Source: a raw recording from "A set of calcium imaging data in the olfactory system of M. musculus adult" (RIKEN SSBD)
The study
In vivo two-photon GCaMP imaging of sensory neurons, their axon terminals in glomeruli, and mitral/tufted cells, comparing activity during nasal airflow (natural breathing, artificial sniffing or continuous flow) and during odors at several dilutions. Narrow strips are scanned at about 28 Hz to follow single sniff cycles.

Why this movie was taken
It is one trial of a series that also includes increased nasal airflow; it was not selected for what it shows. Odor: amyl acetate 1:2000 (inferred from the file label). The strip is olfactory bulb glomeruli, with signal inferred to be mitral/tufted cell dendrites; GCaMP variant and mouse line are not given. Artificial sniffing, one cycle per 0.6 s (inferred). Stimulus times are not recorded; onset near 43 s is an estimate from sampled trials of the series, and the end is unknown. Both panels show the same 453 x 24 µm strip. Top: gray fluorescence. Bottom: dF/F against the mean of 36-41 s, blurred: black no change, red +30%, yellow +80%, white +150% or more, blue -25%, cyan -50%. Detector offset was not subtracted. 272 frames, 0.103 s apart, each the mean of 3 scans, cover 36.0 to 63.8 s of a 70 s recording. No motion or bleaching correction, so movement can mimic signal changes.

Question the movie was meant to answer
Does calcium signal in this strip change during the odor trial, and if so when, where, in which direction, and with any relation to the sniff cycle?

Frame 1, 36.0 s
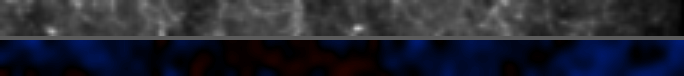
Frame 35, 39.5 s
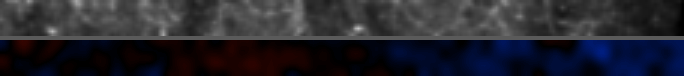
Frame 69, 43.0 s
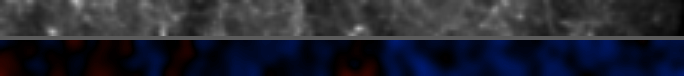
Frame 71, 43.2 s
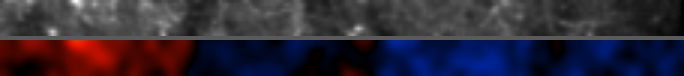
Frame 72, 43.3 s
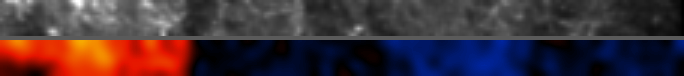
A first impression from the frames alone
Neighbouring territories hold different sniff phases, one nearly half a cycle behind, before, during and after odor. Seen: at 59.3 s the territory beside the gap is raised while the 100 µm territory is low, and the notes measure a delay of about 0.24 s in a 0.6 s cycle. Established: sensory neurons can respond to airflow, and bulb output can lock to different sniff phases. Inference: stable delays suggest glomerulus-specific airflow coding that survives an odor. Nearly opposite phase could mean excitation in one and sniff-paced inhibition in the other rather than a simple delay. Amplitudes of a few percent leave uneven sniff-paced focus change possible.

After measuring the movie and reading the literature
Patches of the smell map pulse out of step
In one strip of a mouse's olfactory bulb, a patch of glowing nerve-cell branches brightens almost half a sniff out of step with two other patches, before, during and after an odor and again in a second recording with stronger airflow, which is probably what the original study already described.

Untested first: no structural channel, no stopped airflow and no change of sniff rate exist here, so cause and mechanism are inferred.

Seen: the strip pulses at the artificial sniff rate, one cycle per 0.598 s, and its patches do so at different times. The middle territory carries a 1.3-3.3% rhythm, above every control frequency in 6 of 6 epochs. It is out of step with the 100 µm territory in 24 of 24 three-cycle blocks, by 105-204 degrees, and with the dim end in 24 of 24, by 134-223 degrees. Epoch lags behind the 100 µm territory are 145, 145 and 146 degrees in the odor movie, about 0.24 s, and 147, 148 and 136 in the increased-airflow movie. This is one pair in one field. Without an airflow trace, lag and lead are equivalent.

The raw data handling could not make this: a simulated in-phase rhythm with the same averaging and blur never gave more than 15 degrees, and subtracting gap background left 130-150 degrees. In-plane movement is far too small. Axial focus is not excluded. Image contrast in the 100 µm territory oscillates with the sniff in 6 of 6 epochs, and in the middle in 2 of 6; uneven calcium or focus could do that. The gap left of the middle oscillates as strongly as the middle, and the middle's phase is less uniform in the airflow movie. Favouring neural activity, odor lowered the 100 µm territory's rhythm from 6.6 to 4.0%, left the middle undiminished and tripled the left rhythm.

The interpretation is partly supported. Territory-specific phase fits well. "Survives an odor" holds for the middle, the 100 µm territory and the dim end, but not for the odor-driven left territory, the actual neighbour, whose phase moved by about 100 degrees. Excitation versus inhibition is open: the middle's mean and rhythm rose with airflow and it rose late after a small dip, but the gap rose almost as much early on.

This is ordinary for the field. The nearest paper I opened, PMC7378796, shows divergent sniff phases in mitral and tufted cells. What remains beyond it, a stable near-antiphase pair of territories, is probably within the source, Iwata, Kiyonari and Imai 2017, whose title and abstract, as I recall it, claim glomerulus-specific airflow phase. I could not open it.

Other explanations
1. Sniff-paced movement or focus change, about 15%. For: contrast inside T100 oscillates at the sniff rate by 3.5-6.2% in 6 of 6 epochs (control maxima 1.2-1.5%); in the middle it exceeds controls in 2 of 6 (both airflow movie) and in the dim end in 2 of 6. Uneven calcium within T100 would do the same; focus cannot be separated from it. Registration of T100 and left oscillated by 0.04-0.21 px in x, which brightness change can also cause. Against: the middle shifts by at most 0.022 px, while a 1 px x-shift changes its mean by only 0.9% and a 1 px y-shift by 0.2%, so in-plane motion cannot give 2%; gradients explain 0-13% of the pattern; odor-selective amplitudes. Axial focus stays open.
2. Sniff-paced inhibition as mechanism, about 45% within the biological account. For: near-antiphase with the dim end, early dip. Against: rise in mean and rhythm with airflow, with the background caveat.
3. Averaging, blur, display, crosstalk: about 2%. A simulated common in-phase rhythm with 3-scan averaging, blur and noise gave lags of -0.3 ± 6.3 degrees, never beyond 15 in 40 runs; subtracting half the gap signal left the lag at 130-150 degrees in 6 of 6 epochs. No repeated frames. Detector offset alters amplitude, not phase.
4. Hemodynamic pulsation: not tested, thought unlikely (about 3%).
5. Mitral versus tufted make-up of the signal: may contribute, not testable here.

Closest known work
Nearest OPENED: PMC7378796. Same: two-photon GCaMP6f shows sniff-locked mitral and tufted cells without odor, with divergent preferred phases; it cites Iwata 2017 for sniff-locking in population calcium averages and a phase advance with artificial airflow frequency. Differs: somata and sensory terminals, natural breathing, phases by cell type and not by glomerulus pair. Left as new against it: one near-antiphase pair of territories in one strip, held through odor and airflow increase, which the source paper probably covers.
Probable source, not opened: Iwata et al. 2017 (no PMC id found).
PMC6597857 (opened in passages): artificial inhalation; phasic suppression by clean air in 21 of 231 superficial tufted and 2 of 89 mitral cells, the basis of the inhibition rival. Differs: 0.25 Hz, single cells.
PMC13116878 (opened in passages): glomerulus-specific, airflow-dependent basal activity; no sniff phases.
PMC5179112 (opened in passages): unit-specific respiratory tuning of mitral/tufted cells; electrophysiology.

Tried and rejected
Noise: rejected, 6 of 6 epochs above control frequencies. In-plane motion: rejected by shift size. Averaging, blur and gap background: rejected. Repeated frames: none. A phase map fixed everywhere through odor: rejected, left shifts by about 100 degrees. Not resolved: axial focus (the contrast test came out against me in T100), fixed seconds versus fixed cycle fraction, lag versus lead, excitation versus inhibition. The bright spot in the gap is a poor structural reference: 0.2-3.4% with inconsistent lag.

